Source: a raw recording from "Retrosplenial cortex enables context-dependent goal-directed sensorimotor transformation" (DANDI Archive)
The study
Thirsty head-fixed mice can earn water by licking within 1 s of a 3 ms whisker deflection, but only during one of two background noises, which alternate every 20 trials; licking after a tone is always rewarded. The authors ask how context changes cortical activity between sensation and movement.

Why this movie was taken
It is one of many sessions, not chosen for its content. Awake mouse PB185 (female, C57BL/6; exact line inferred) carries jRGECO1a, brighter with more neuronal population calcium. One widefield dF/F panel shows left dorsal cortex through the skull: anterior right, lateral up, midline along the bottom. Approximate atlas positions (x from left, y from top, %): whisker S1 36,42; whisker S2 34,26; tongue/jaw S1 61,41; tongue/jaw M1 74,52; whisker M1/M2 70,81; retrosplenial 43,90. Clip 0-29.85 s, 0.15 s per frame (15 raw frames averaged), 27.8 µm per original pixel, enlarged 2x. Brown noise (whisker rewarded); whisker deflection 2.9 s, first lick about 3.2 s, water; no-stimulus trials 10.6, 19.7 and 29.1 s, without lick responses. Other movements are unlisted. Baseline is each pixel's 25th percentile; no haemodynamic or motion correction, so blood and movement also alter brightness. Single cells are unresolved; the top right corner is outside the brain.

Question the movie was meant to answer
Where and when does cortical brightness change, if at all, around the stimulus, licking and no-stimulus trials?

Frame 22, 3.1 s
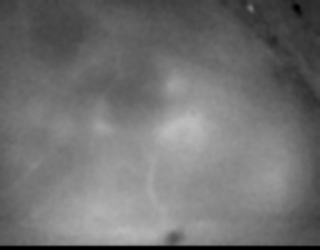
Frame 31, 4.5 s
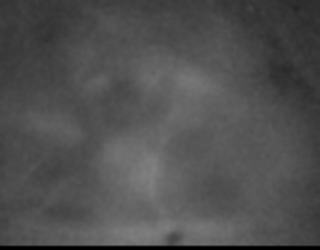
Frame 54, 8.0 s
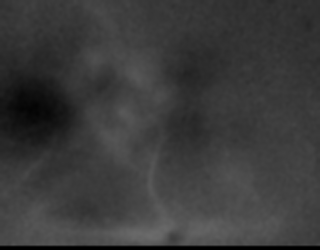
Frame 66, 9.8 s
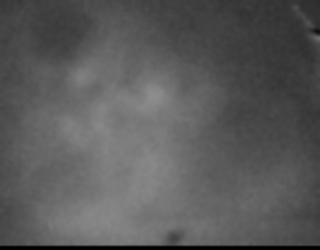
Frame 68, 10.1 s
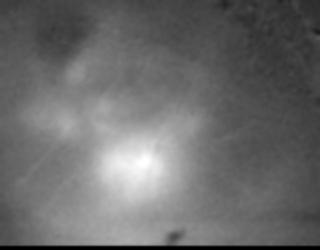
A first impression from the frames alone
Probable auditory cortex is left out of each early movement-like surge. Seen: in the lick-related surge (3.1-4.2 s), at the start of the limb bout (9.8-10.2 s) and in the 17.6 s surge, a similar rounded patch stays darker than the rising cortex around it. It is not an optically dead zone, because nearly the same place is among the brighter regions at 0.8 and 5.8 s, and the adjoining strip brightens later in the limb bout (10.9-12.2 s). Established: in other work, movement suppresses auditory cortical responses, and here brown noise plays throughout. Inference: movement-related suppression could hold auditory cortex down at movement onset, with a later rise from self-generated sound or release. The notes mention lagging lateral cortex but not that one patch is skipped repeatedly. The patch may fail to rise rather than truly fall, and three surges are few.

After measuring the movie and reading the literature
Back-side cortex patch joins little in surges
In 49 of 54 brightness surges across three mice, one rounded patch at the back and side of the cortex rose less than its surroundings, but it also sinks less when the cortex dims and lies just behind the tone-responding spot, so the movie does not show movement silencing hearing cortex.

What is missing comes first: no tone was played in any clip from this mouse, movements are not tracked, blood signals are not removed, and the only calcium-blind mouse did not lick. Area and mechanism are therefore untested.

What is seen: a rounded area about 0.8 mm across, near 16% across and 11% down, stays darker than its surround at the lick, at the start of the limb bout and, more weakly, at 17.6 s [10, 21]. At 10.2 s it stood at 1.2% against 3.8% in the ring [21]. It can brighten to about 3% at other moments [1, 9].

It repeats. The core rose less than its ring at 49 of 54 brightness surges in five calcium clips from three mice, with laser frames excluded, and at 0 of 6 in one tdTomato mouse [29].

Two parts of the first reading fail. Place: one tone in each of two other mice gives lateral peaks at (77,40) and (82,52), at the nominal auditory point; the gap lies about 0.45 mm behind and lateral [17, 21]. It may be auditory belt or temporal association cortex. The strip bright in the limb bout lies nearer the tone site [10]. At the tone site the deficit is absent statistically in three of five clips but present in two [21].

Mechanism: suppression predicts a fall, yet the core fell at 5 of 54 surges [29]. The contrast also reverses when the cortex dims, in all five clips [29], so the patch follows less in both directions. After the main lick it dropped by 1.57, but its ring dropped by 1.21 [29]. It did end below its pre-stimulus level while global brightness was higher; of six licks this happened in two, and in the second its ring and the tone site fell further [29].

My reading is a distinct module, found at nearly the same place in all five calcium clips [17], that is weakly tied to whole-cortex brightness. Several measurements weaken it. Between 2% and 8% of equal-sized discs rise even less, mostly at the lateral edge. Scaled by quiet variability, the patch is unremarkable in two clips (31st and 37th percentile), where its quiet signal is about half that of the tone site [29]. Low signal at the edge is thus a real rival, and dividing by baseline or scattered light could contribute. Subtracting a constant baseline could not make the changes.

In the passages read, the source paper describes auditory cortex for tones and context switches and not this gap [8, 11, 28]. The nearest work, PMC5883328, already shows that areas couple differently to running, with auditory cortex positive [18]; other opened work finds raised ongoing auditory activity in locomotion [25]. What remains new is the position of the patch. A tone map, tracked movements and haemodynamic correction over whole sessions would settle it.

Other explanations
1. Low signal at the lateral edge (optics, focus, scatter). About 20%. For: other low discs lie on the lateral rim; quiet SD of the core is about half that of the tone site in other4 and PB178 (0.36 vs 0.63; 0.32 vs 0.73) [29]. Against: core and tone-site quiet SD are similar in main, other6 and PB174 (0.60/0.72, 0.64/0.65, 0.79/0.68) [29]; the hole is rounded, and swings to about 3% alone [9, 10].
2. Haemodynamic or motion dip. About 10%. Against: in the tdTomato mouse the core rose more than the ring at 6 of 6 surges [29]. Still open: one different mouse, no licks, a strongly moving lateral edge. A negative vascular share at lick onset is not excluded.
3. Movement suppression of auditory cortex. About 10%. For: after the main lick the core is below its pre-stimulus level (-0.80) while global is +2.08; core is below ring at 5 of 6 licks across movies (one by only 0.10) [29]. At the tone site itself the deficit is present in other4 and PB178 (p 0.021, 0.005) [21]. Against: the core fell at only 5 of 54 surges; of 6 licks it is below pre-stimulus level in 2, and in the second the ring and tone site fell more [29]; tone site not significant in main, other6, PB174 (p 0.13, 0.47, 0.60) [21]; the hole is about 0.45 mm off the tone peak; opened papers report raised ongoing auditory activity or depolarisation with running [18, 25].

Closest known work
Nearest: PMC5883328 (opened, by passages): voltage imaging across mouse cortex, showing that arousal and running affect areas differently. Same: area-dependent coupling to state. Differs: auditory cortex correlates positively with running (depolarisation then hyperpolarisation); barrel cortex hyperpolarises. Left as new: only the position of a weakly coupled patch behind the tone peak, in three mice.
PMC10499203 (opened): auditory cortex in locomotion; sound responses shrink but ongoing activity rises on average. Two-photon, locomotion.
PMC13326863 (opened): auditory neurons excited or suppressed at whisking; locomotion, not whisking, suppresses tone responses. Single cells.
PMC8285666 (opened): same laboratory; whisker-lick task, global activation largely from movement, transient suppression in orofacial cortex. No posterolateral patch in the passages read.
PMC11136495 (opened): pan-cortical two-photon imaging with lateral areas; state effects are not uniform. No skipped patch in the passages read.
PMC7179949 (opened): widefield decomposition into atlas-bound modules, auditory included; a method.
All were read as keyword passages.

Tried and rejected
A minimum search on rise maps missed the patch for the lick (39,89) and only neared it for limb (68,18) and 17.6 s (66,36) [9]; I used local centroids and a fixed core/ring contrast [21].
Frame-wise count (core fell in 14 of 98 rise frames [21]) replaced by separate surges (5 of 54), since neighbouring frames are not independent [29].
Laser frames, first left in, were excluded on re-test; 13 of 15 remain [29].
Optical dead zone rejected [1, 9]. Saturation: at most 2% white pixels in any frame; in the frames shown the patch was not white [1, 10].
Some difference maps were one frame late (17.6 s) and not used [12].
Ring z-scores were not used as evidence, because the larger area lowers its SD; same-size discs were used [29].
"The bright strip is the skipped patch released later" rejected: it is a different site nearer the tone peak [10, 17].
Processing: the 25th-percentile subtraction is a constant per pixel, so it cannot make these changes, but it shifts absolute levels. Dividing by baseline fluorescence and scattered light can alter gain and edges. Averaging 15 frames hides order within 0.15 s. Thirty-second excerpts limit the count.

